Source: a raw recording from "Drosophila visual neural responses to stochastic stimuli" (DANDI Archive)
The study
The authors alter ion channel expression in single cell types of the fly motion-detection circuit and ask how the timing of excitatory and inhibitory inputs relates to the speed tuning of the direction-selective T4 (light-edge) and T5 (dark-edge) neurons.

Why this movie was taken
It is one of many recordings in the collection. Going by its label (T4T5_GC6f_SloRNAi), it is a genetic control carrying the slo RNAi transgene with no target cell type. The optic lobe of a living female Drosophila is imaged by two-photon microscopy (930 nm); T4 and T5 express GCaMP6f, brighter when calcium rises. Left: fluorescence, fixed contrast. Right: dF/F against each pixel's 25th percentile in this clip, -68.3% (black) to +769.6% (white). The clip covers 0 to 59.69 s: raw frames 1-780 of 12762, 4 averaged per frame, about 0.31 s apart (taking 13 Hz as correct). The scale is not recorded. The session used visual stimuli, but what was shown when is not stored; horizontal stripes or uniform flicker are probably stray stimulus light. Stored frames appear motion-corrected; 191 raw frames with large shifts were moved back, so black margins and jumps are processing effects, and changes along margins need caution. Bleaching was not corrected.

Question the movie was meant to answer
In this control, do T4 and T5 signals change during the session, where and when?

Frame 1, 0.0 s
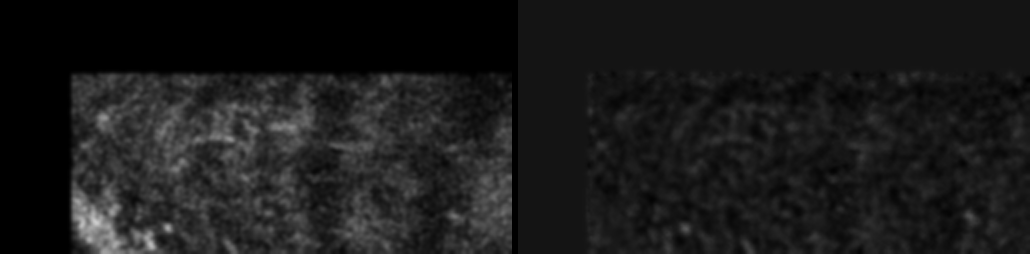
T4 and T5 are the first strongly direction-selective neurons in the fly's ON and OFF motion pathways. T4 dendrites in the proximal medulla sample light-edge signals, mainly excitation from Mi1 and Tm3 flanked by inhibition from cells such as Mi4 and Mi9. T5 dendrites in the first lobula layer sample dark-edge signals from Tm cells and CT1. Offsets in the timing of these inputs make each neuron favour one direction, and axons sharing a preference converge on one of four lobula plate layers. Slo is the BK potassium channel, opened by calcium and depolarisation, so losing it from an input neuron could reshape that cell's timing. Here the RNAi has no target cell type, so the circuit should have normal Slo and serve as a reference for calcium entry into T4 and T5.

At the start the neurons look close to rest: GCaMP6f shows faint, thin neurites in a dim neuropil, and dF/F stays near baseline apart from a few weak specks, not clearly above noise. The bright corner tissue has little matching dF/F, so it probably holds more indicator or higher resting calcium rather than an active response. The lobula plate layers cannot be assigned, nor T4 separated from T5.

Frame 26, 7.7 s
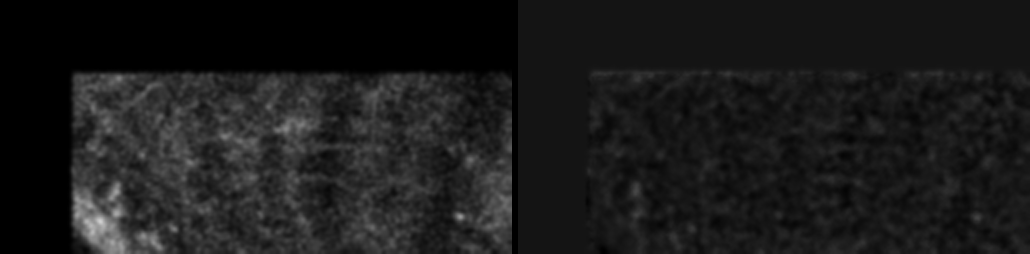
T4 and T5 show no sustained calcium response over these 7.7 s: dF/F across the neuropil ends as low as it began, and no layer-like band or column brightens and then decays. GCaMP6f typically takes a few hundred milliseconds or more to decay, so brief events could fall between the moments compared here. The clearest candidate is at 3.7 s, when thin lines and a few specks sharpen at scattered sites, but they have faded by 5.2 s. Because the tissue also shifts around then, brain movement bringing different neurites into focus is as likely as calcium entry. Some of the horizontal lines may be stray stimulus light.

The bright corner tissue keeps its rough shape with little dF/F, which supports high indicator or resting calcium there. The thin lines I called neurites at 0.0 s do not persist in place, so that identification is uncertain. The quiet suggests weak drive to these cells, or no effective motion stimulus, but the stimulus is unknown.

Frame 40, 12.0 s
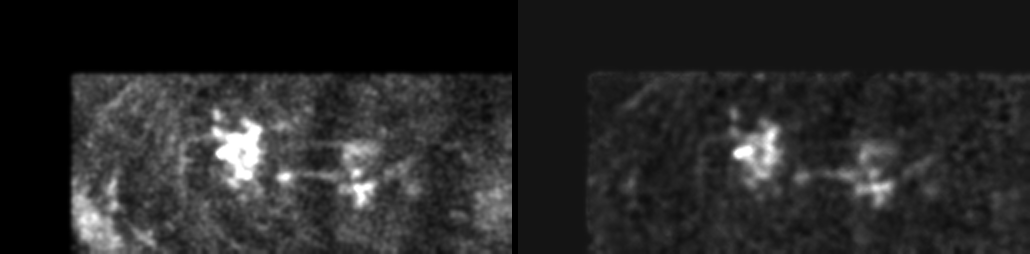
T4/T5 neurons now give the first clear calcium response, and it travels up the neuropil. The corner tissue responds first. It brightens in place from about 10.2 s, keeps its lobed outline, roughly doubles its fluorescence by 10.8-11.1 s and then slowly decays, so it is active here and not just rich in indicator. Short streaks light up at the lower edge of the neuropil at 11.1 s and grow into a cluster by 11.4 s. By 12.0 s those sites are near baseline, while a larger cluster has appeared farther up, with a strong partner across the dark band. The margins hardly move from 11.1 to 12.0 s, and dF/F in the neuropil rises by several hundred percent, so tissue displacement is an unlikely cause.

Because neighbouring columns view neighbouring points in space, an edge sweeping across the eye would probably activate the cells in this order. The partner trails the main cluster by about 0.3 s at each level, which a tilt of the columns across the field could explain. The paired clusters suggest dendrites and terminals of the same cells or a small group, but which is which is unclear. A thin process runs from the partner across the band to a bright spot beside the main cluster, without clearly joining it; it follows a faint line visible earlier, so I favour a neurite over stray light there.

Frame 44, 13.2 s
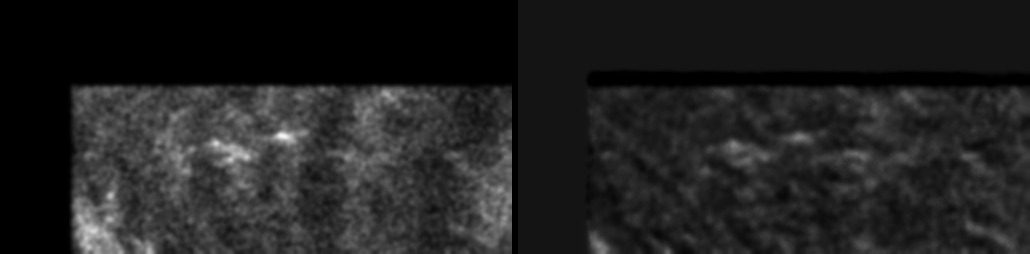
The calcium response in T4/T5 keeps travelling up the neuropil and then subsides within about a second. At 12.3 s the main cluster breaks into separate puncta, with its upper part still bright. Across the dark band, the lower patch dims as the one above it brightens. The lower connecting process fades in place while a second, parallel one sharpens above, so activity has passed to neighbouring neurites rather than the tissue sliding. This strengthens the case for an edge sweeping across neighbouring columns, though its direction on the eye remains unknown.

By 12.6 s the response is weaker and has reached the top of the visible neuropil; by 12.9 s the main side holds only faint patches while the far side is active at its top, again trailing slightly. The whole wave takes about 1.5-2 s to cross the view. This pace fits calcium clearance plus GCaMP6f unbinding, but brain movement begins here, so lost focus may exaggerate the drop. The short streaks at 13.2 s are probably residual signal distorted by motion, not a new response.

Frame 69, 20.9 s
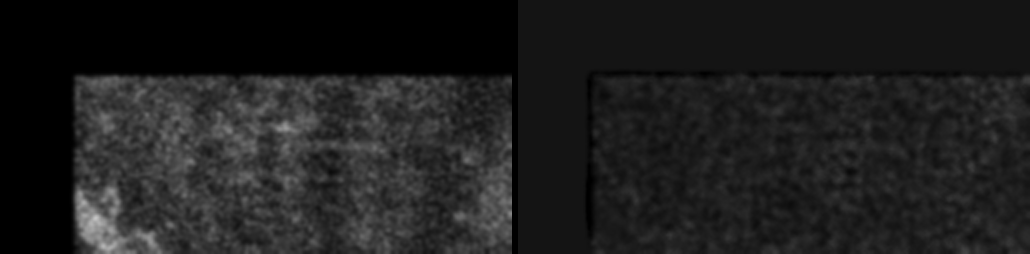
T4/T5 show no second wave, and the calcium left by the first one clears over several seconds. Most of the response has gone by 14.5 s, but the upper cluster keeps a dim outline to about 17 s before it blends in. Calcium pumps and exchangers have probably restored low calcium once the input drive ended, as expected for neurons that respond transiently to a passing edge. The weak, scattered dF/F texture at 18.5 s fits brain movement better than activity.

The whole field also stays brighter than before the wave, by a similar amount in the neuropil and in the dark band. An even rise of that kind is more likely stray light from a brighter screen than calcium, because calcium signals would favour the neuropil. If so, the edge that passed was probably a light one, which drives T4 rather than T5, and the quiet since then fits a steady bright scene; the stimulus record is needed to confirm this.

The spot beside the dark band remains faintly visible with little dF/F. It is probably a neurite with more indicator or resting calcium, so part of its brightness at 13.2 s may have been resting structure moved by the tissue shift. The faint line crossing the band at 20.9 s could be a neurite or stray light.

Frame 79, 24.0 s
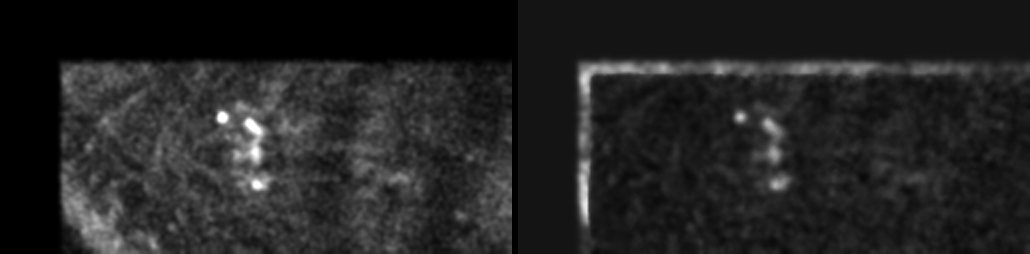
Several T4/T5 neurites give a second calcium response after about ten seconds of quiet. The neuropil stays near rest through 23.1 s and shows only weak, scattered texture at 23.4 s. At 23.7 s a string of puncta lights up along one side of the dark band, reaching far down the neuropil. By 24.0 s the puncta are brighter, the lowest faint part has gone, and a round spot stands beside the upper end. Across the band a much fainter patch has appeared, while the lower neuropil there is already quiet. The order again runs upward, though weakly: the lower sites drop out first, but most of the string brightens almost together.

The diffuse background, raised since the first wave, has been falling since about 21.5 s, in the dark band as well as the neuropil. If that is stray screen light, the scene is darkening, and a dark edge driving T5 would be a likely cause.

The brain is also moving: the corner tissue loses its lobed outline and faint fibres appear away from the puncta, suggesting a focus change. The puncta far exceed their surroundings and brighten between 23.7 and 24.0 s with little change in the margins, which favours calcium entry. Unlike before the first wave, the corner tissue does not brighten. The bright dF/F margin is a motion-correction effect.

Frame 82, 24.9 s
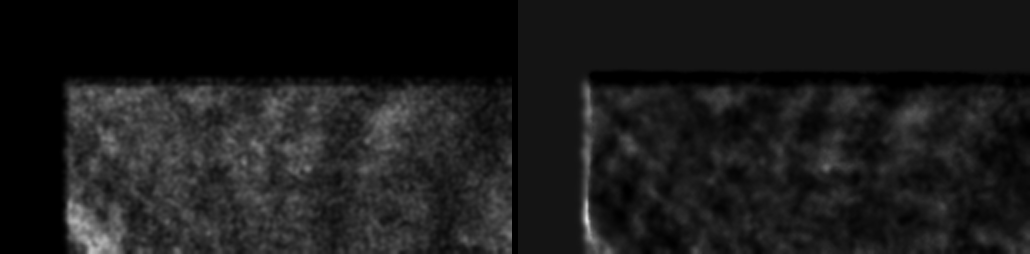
The T4/T5 neurites lose their calcium signal within about 0.6 s, which favours a brief response over resting structure coming into focus. At 24.3 s the string of puncta dims largely in place while the corner tissue barely moves, as expected if calcium entry has stopped and clearance plus GCaMP6f unbinding take over. The lowest punctum fades more completely than the upper ones. Across the dark band, a modest patch appears higher and nearer the band than the faint one at 24.0 s, with thin lines crossing between the two sides.

By 24.6 s only a dim outline of the string remains, but the far side is now brightest still higher up, and at 24.9 s a patch glows near the top there. Activity on that side therefore moves up the neuropil over about a second, in the same order as the first wave, as another edge passing neighbouring columns would cause. The signals are weak, so I hold this less firmly than the first wave.

The string is lost by 24.9 s as the brain shifts, so defocus may exaggerate its late decline. Most of the blotchy dF/F at 24.9 s is probably misaligned baseline.

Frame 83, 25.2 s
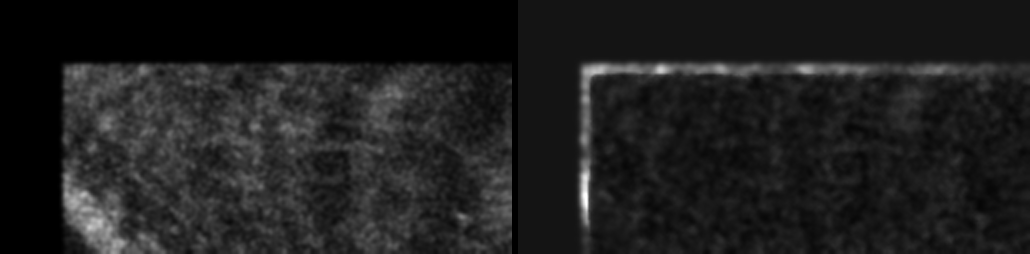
T4/T5 calcium is nearly back to rest by 25.2 s, about 1.5 s after the second response appeared. No string of puncta remains beside the dark band, and dF/F is low across most of the neuropil. The corner tissue is again well defined, so the brain has probably settled closer to its usual position. The puncta stay absent, so defocus alone is unlikely to explain their loss at 24.9 s, which supports calcium clearance after a brief input, although a remaining depth difference cannot be excluded.

One patch persists across the band, near the top of the visible neuropil, with modestly raised dF/F. It lies where the far-side activity was heading, so it is probably the last part of the upward response, still decaying. A resting neurite moved by the tissue shift is less likely, because no comparable patch was visible there before the response.

The blotchy dF/F of 24.9 s vanishes within one frame, as expected of misalignment rather than GCaMP6f decay. The bright margins are a motion-correction effect.

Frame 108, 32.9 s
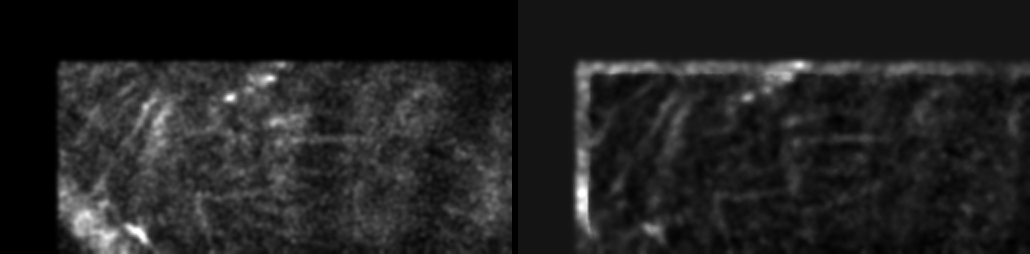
T4/T5 neurons stay near resting calcium from 25.2 to about 30.5 s, with low, even dF/F and no lasting cluster, so the second response left no sustained activity. The brain then moves: detail blurs by 31.7 s, when the broad dF/F bands probably reflect a misaligned baseline, and the corner tissue changes shape and gains a sharp bright piece. Separate slanted neurites stand out beside the corner tissue and thin processes cross the neuropil. So many structures sharpening together suggests a new focal plane, with the slanted fibres perhaps a bundle of T4/T5 axons.

A few puncta behave differently and may carry a small calcium response. At 32.3 s they lie below the top of the neuropil; by 32.6 s those dim while others appear above, and by 32.9 s a bright string sits at the upper edge. The margins and corner tissue hold nearly still over these frames, so sliding tissue does not explain the upward step. A drifting focal plane could still expose different neurites in turn, and dF/F of the puncta touching the margin cannot be trusted; fading in place would help decide.

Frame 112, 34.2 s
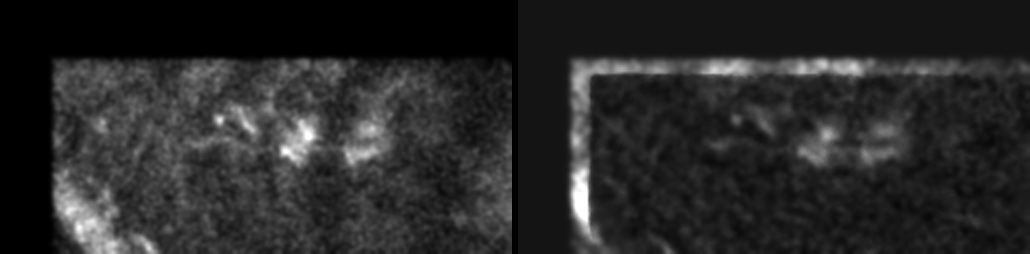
T4/T5 neurons probably produce a third calcium response at 34.2 s, paired across the dark band as in the first wave. Two patches are faint at 33.8 s, then brighten into compact clusters by 34.2 s, with dF/F up by a few hundred percent and a faint process between them. A branched neurite and a small spot light up beside them. Nearly simultaneous activity on both sides fits dendrites and axon terminals of the same columns, though I can't trace the connection.

Focus confounds this: the slanted fibres and thin processes fade by 33.5 s as the tissue blurs and shifts, then detail sharpens with the clusters. But the surrounding neuropil stays dim, which favours at least some calcium entry.

Before that, at 33.2 s, the lower puncta of the earlier string dim while its uppermost one brightens at the margin, and a patch across the band brightens and largely fades by 33.5 s. That could be a brief upward-moving response, but the new clusters lie lower, so they don't simply continue it.

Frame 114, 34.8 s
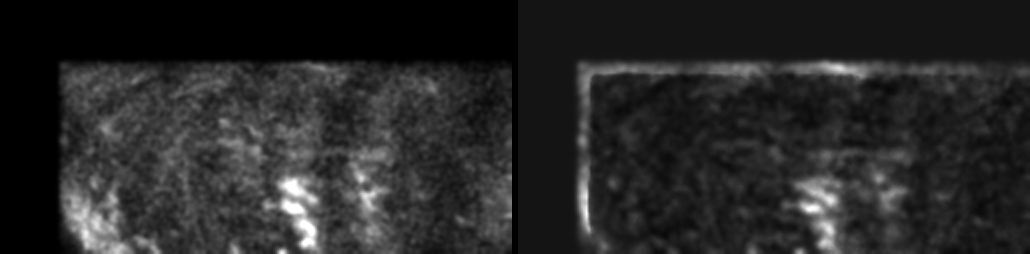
T4/T5 neurons now give a clear travelling calcium response, moving down the neuropil, opposite to the first wave. At 34.5 s the paired clusters of 34.2 s give way to new puncta just below them on both sides of the dark band. By 34.8 s the main cluster is a strong chain reaching the lower edge of view, and its former sites are near rest. The thin process across the band stays almost in place, and the corner tissue shifts far less than the activity travels, so neighbouring columns are probably being recruited in turn rather than tissue sliding or refocusing. This strengthens the calcium reading I hedged at 34.2 s.

An edge moving the opposite way across the eye would explain the order, perhaps driving subtypes with the opposite preference, though I can't assign layers. Across the band the signal dims by 34.8 s while the main chain stays bright; unequal input, different decay, or the small late shift could account for that.

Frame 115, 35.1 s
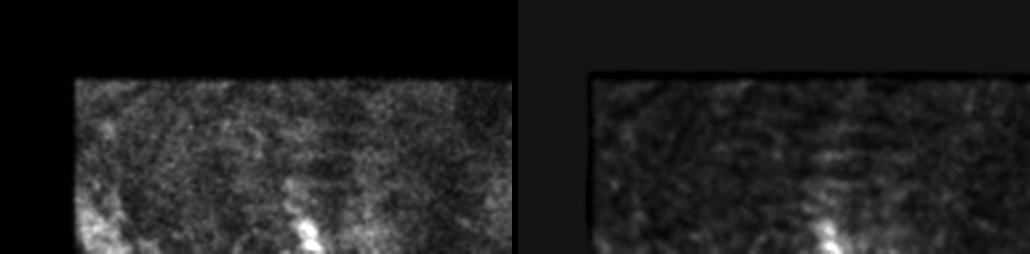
The T4/T5 response is now leaving the field of view, with calcium falling first in the neurites recruited earlier. The upper puncta of the main chain, strong at 34.8 s, drop to a faint outline, while the lowest part at the edge of view stays bright and almost in place. That order supports a wave travelling down the neuropil: cells driven first lose their input first, and calcium clearance and GCaMP6f unbinding follow column by column. Whether it continues beyond the edge cannot be seen.

Across the dark band, the discrete puncta fade to a diffuse glow near the lower edge, probably residual calcium blurred by a focus change. The brain moves here, as the shifted margins show, and such a large loss within 0.3 s is fast for GCaMP6f, so defocus may exaggerate it. Still, a small spot near the corner tissue keeps its place and the lowest punctum stays compact, so sideways sliding does not explain the fading. The weak horizontal bands could be stray light.

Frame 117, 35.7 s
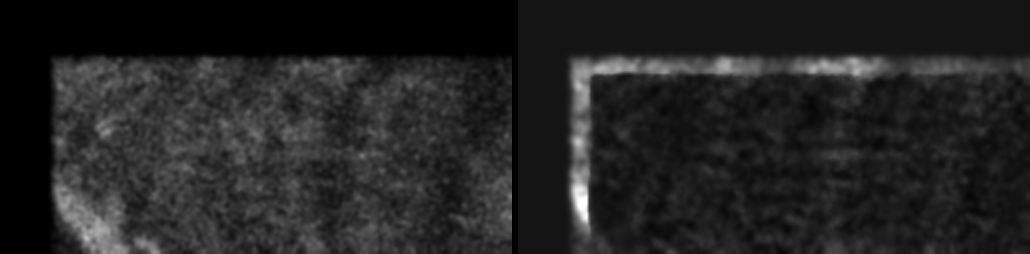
T4/T5 calcium returns close to rest, ending the downward wave in the visible neuropil about 1.5 s after it became clear at 34.2 s. By 35.4 s the compact puncta at the lower edge have collapsed to a faint trace on either side of the dark band, and by 35.7 s dF/F there barely exceeds its surroundings. The cells recruited last therefore also lose their signal last, which completes the column-by-column order. Falling input followed by calcium clearance and GCaMP6f unbinding would explain this.

Most of the drop comes while the corner tissue and the small spot beside it hold their positions, so sideways sliding is not the cause. Such a steep loss may still include a slight depth change: by 35.7 s the faint slanted fibres have blurred away and the corner tissue has altered its outline. No new cluster replaces the wave, although cells beyond the edge may still be active. The bright dF/F margin is a motion-correction effect.

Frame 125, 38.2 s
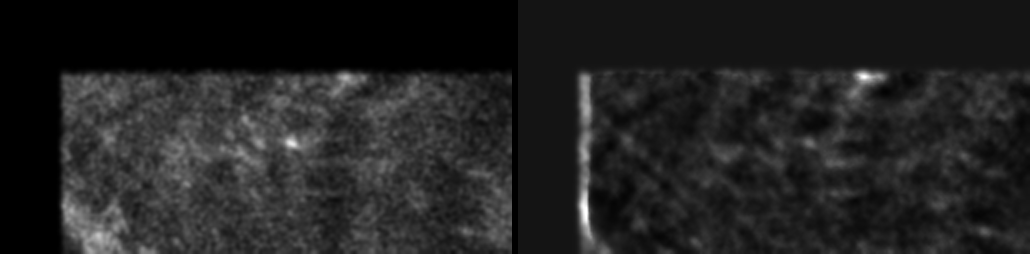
Most T4/T5 neurons in view stay near resting calcium, but a small group at the top of the view probably gives a brief response on both sides of the dark band. A neurite at the upper edge beside the band is weak at 36.3 s, peaks at 36.9-37.2 s and is much weaker by 37.8 s. Its dF/F is inflated by the margin, but raw fluorescence follows the same rise and fall. Across the band a broader, fainter patch near the upper edge rises at 36.6 s, peaks at 36.9 s and fades over the same second. The spot beside the band stays sharp as the edge neurite dims, so falling calcium is more likely than lost focus. No wave spreads down the neuropil; a stimulus just reaching these columns, or a wave mostly out of view, could explain that.

The diffuse background has risen since about 32.5 s, in the dark band too, and levels off near 37.5 s. If this is stray screen light, a light edge has been brightening the scene, which would favour T4 for the recent activity.

The spot beside the band emerges by 36.9 s and sharpens through 38.2 s with only slight dF/F, along with a thin bent process beyond it. Both outlast the edge response, so they are probably indicator-rich neurites returning to focus. The brain shifts at 38.2 s, so the faint streaks and the edge neurite's slight recovery are not clear new activity.

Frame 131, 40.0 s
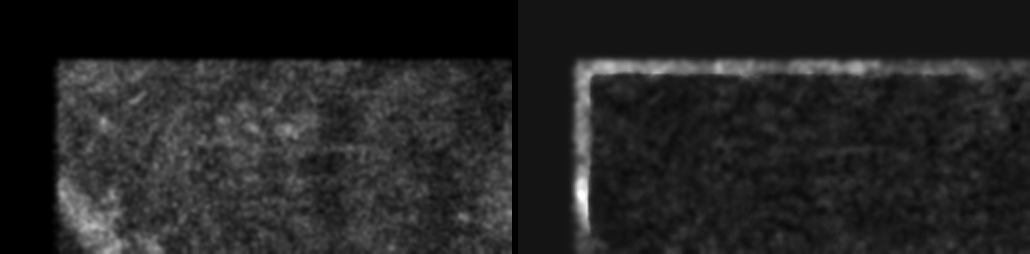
T4/T5 neurons settle back to rest, with no new wave in the visible neuropil. At 38.5 s, faint patches and short streaks lie along the upper edge and on both sides of the dark band, but they blur by 38.8 s and are largely gone by 39.4 s. They arise while the brain is shifting and dF/F is only modestly raised, so refocused neurites and misaligned baseline are as likely as weak calcium entry.

The edge neurite does not regain its earlier brightness, even though the shift brings slightly more tissue into view there. This fits the end of a brief local response, although a depth change could also hide it. The spot beside the band softens at 38.8 s and survives as a dim blotch among others with little dF/F, which supports resting indicator moving through focus. By 40.0 s dF/F is low and even; the bright margin strip is a motion-correction effect.

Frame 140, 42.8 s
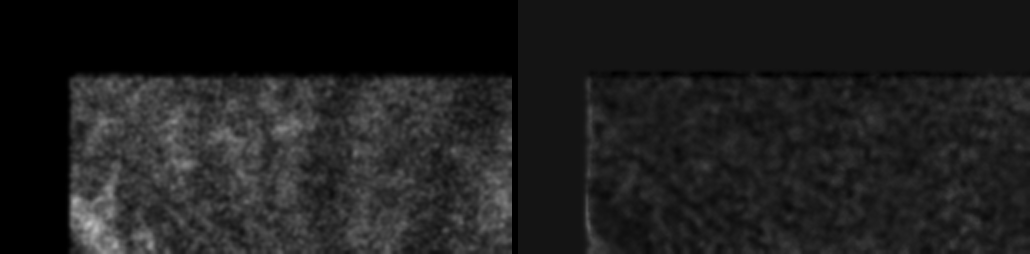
T4/T5 neurons remain near resting calcium, with no new wave or local response in the moments compared. dF/F stays low and even across the neuropil from 40.0 to 42.8 s, so the downward wave and the brief edge response left no visible lasting calcium elevation. Weak stimulus drive, or motion outside these cells' receptive fields or preferred directions, could explain the quiet.

Faint slanted fibres and a small spot appear near the corner tissue at 40.9-41.2 s, and a thin line crosses the dark band. Their dF/F is barely raised, so they are probably resting neurites passing through focus, though the line could be stray light.

The brain then shifts: detail blurs at 41.8 s, when weak vertical dF/F bands probably reflect a misaligned baseline, and the corner tissue regains a sharper outline by 42.8 s. The neuropil looks patchier then without a matching dF/F rise, which suggests refocused resting structure rather than calcium entry. The bright margin largely disappears with this shift, confirming it was not neural activity.

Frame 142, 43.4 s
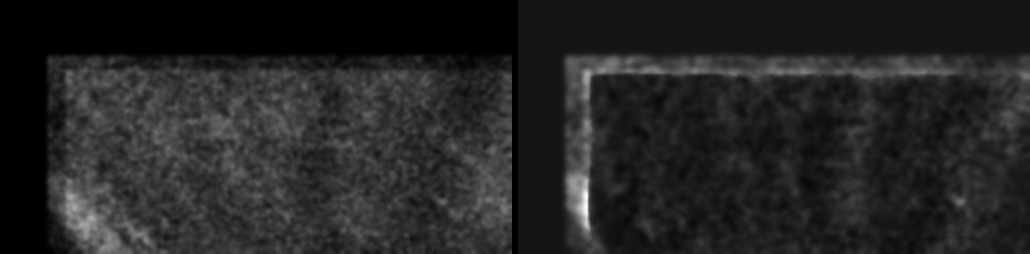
T4/T5 neurons stay near resting calcium, with no cluster or wave recruited across the neuropil. At 43.1 s a thin process crosses the dark band and a small spot appears in the neuropil beyond it, but both have only slightly raised dF/F. By 43.4 s the process is barely detectable, while the spot survives, smaller, displaced in roughly the same direction as the corner tissue. The spot is therefore probably a neurite carried along by the moving brain. A weak local calcium rise is possible, but its timing suggests refocused resting structure; the line could also be stray light.

The brain shifts substantially by 43.4 s: the patchy neuropil blurs and the corner tissue loses its branched outline. The broad dF/F bands beside the dark band that appear then lack any matching bright cluster in fluorescence, so they probably reflect tissue moving over a misaligned baseline. The bright margin returns with this shift and is again a motion-correction effect.

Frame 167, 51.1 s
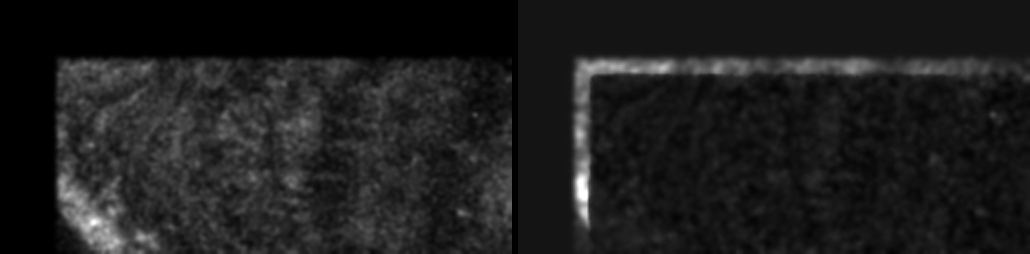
T4/T5 neurons give a further travelling calcium response at 45.8-47.4 s, moving down the neuropil on both sides of the dark band. At 45.8 s a hooked neurite brightens beside the band near the top of the view. By 46.2 s it has been joined by puncta just below, and by 46.5 s the hook has dimmed while a chain lower down is bright, with a strong partner across the band. At 46.8 s both have shifted lower again, and by 47.1-47.4 s only diffuse glows remain near the lower edge. Peak dF/F is about 300-400%. The margins and corner tissue hold nearly still from 45.5 to 47.4 s, so sliding tissue does not explain this order, which suits neighbouring columns recruited in turn by a passing edge. The order matches the downward wave at 34.2-35.4 s, but the response is weaker.

The diffuse background, in the dark band too, falls from about 44 to 49 s. If it is stray screen light, a dark edge darkened the scene, which would favour T5.

Otherwise the cells stay near rest. A short slanted process brightens at 49.8 s and has gone by 50.2 s, faster than GCaMP6f usually decays, so a passing depth change is as likely as calcium entry. The parallel slanted fibres that sharpen beside the corner tissue at 47.4 s have only slight dF/F and fade gradually, so they are probably resting axons passing through focus. The small spot beyond the band persists with little dF/F by 51.1 s, supporting a resting neurite.

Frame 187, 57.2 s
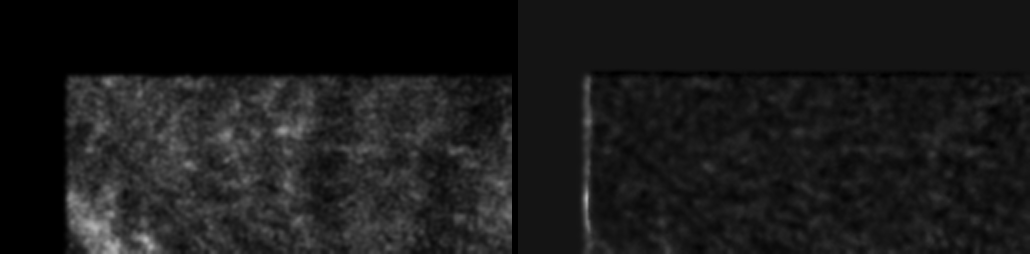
T4/T5 neurons stay near resting calcium from 51.1 to 57.2 s, with no wave or compact cluster recruited on either side of the dark band. The moments compared are about a second apart, so a response as brief as the earlier ones could be missed.

The only marked change is at 56.3 s, when several patches beside the band, slanted fibres near the corner tissue and the small spot beyond the band all gain modest dF/F. They sharpen together while the tissue shifts, and most are gone by 57.2 s after a further shift, so resting neurites moving over a misaligned baseline are more likely than calcium entry, though a weak local response cannot be excluded. The spot's coming and going also fits changes in focus.

At 57.2 s the neuropil looks patchy, with a brighter spot beside the band, yet dF/F is low and even, as at 42.8 s. This probably reflects uneven resting indicator. The slanted line near the upper edge at 54.2 s is similarly faint and is probably a resting axon.

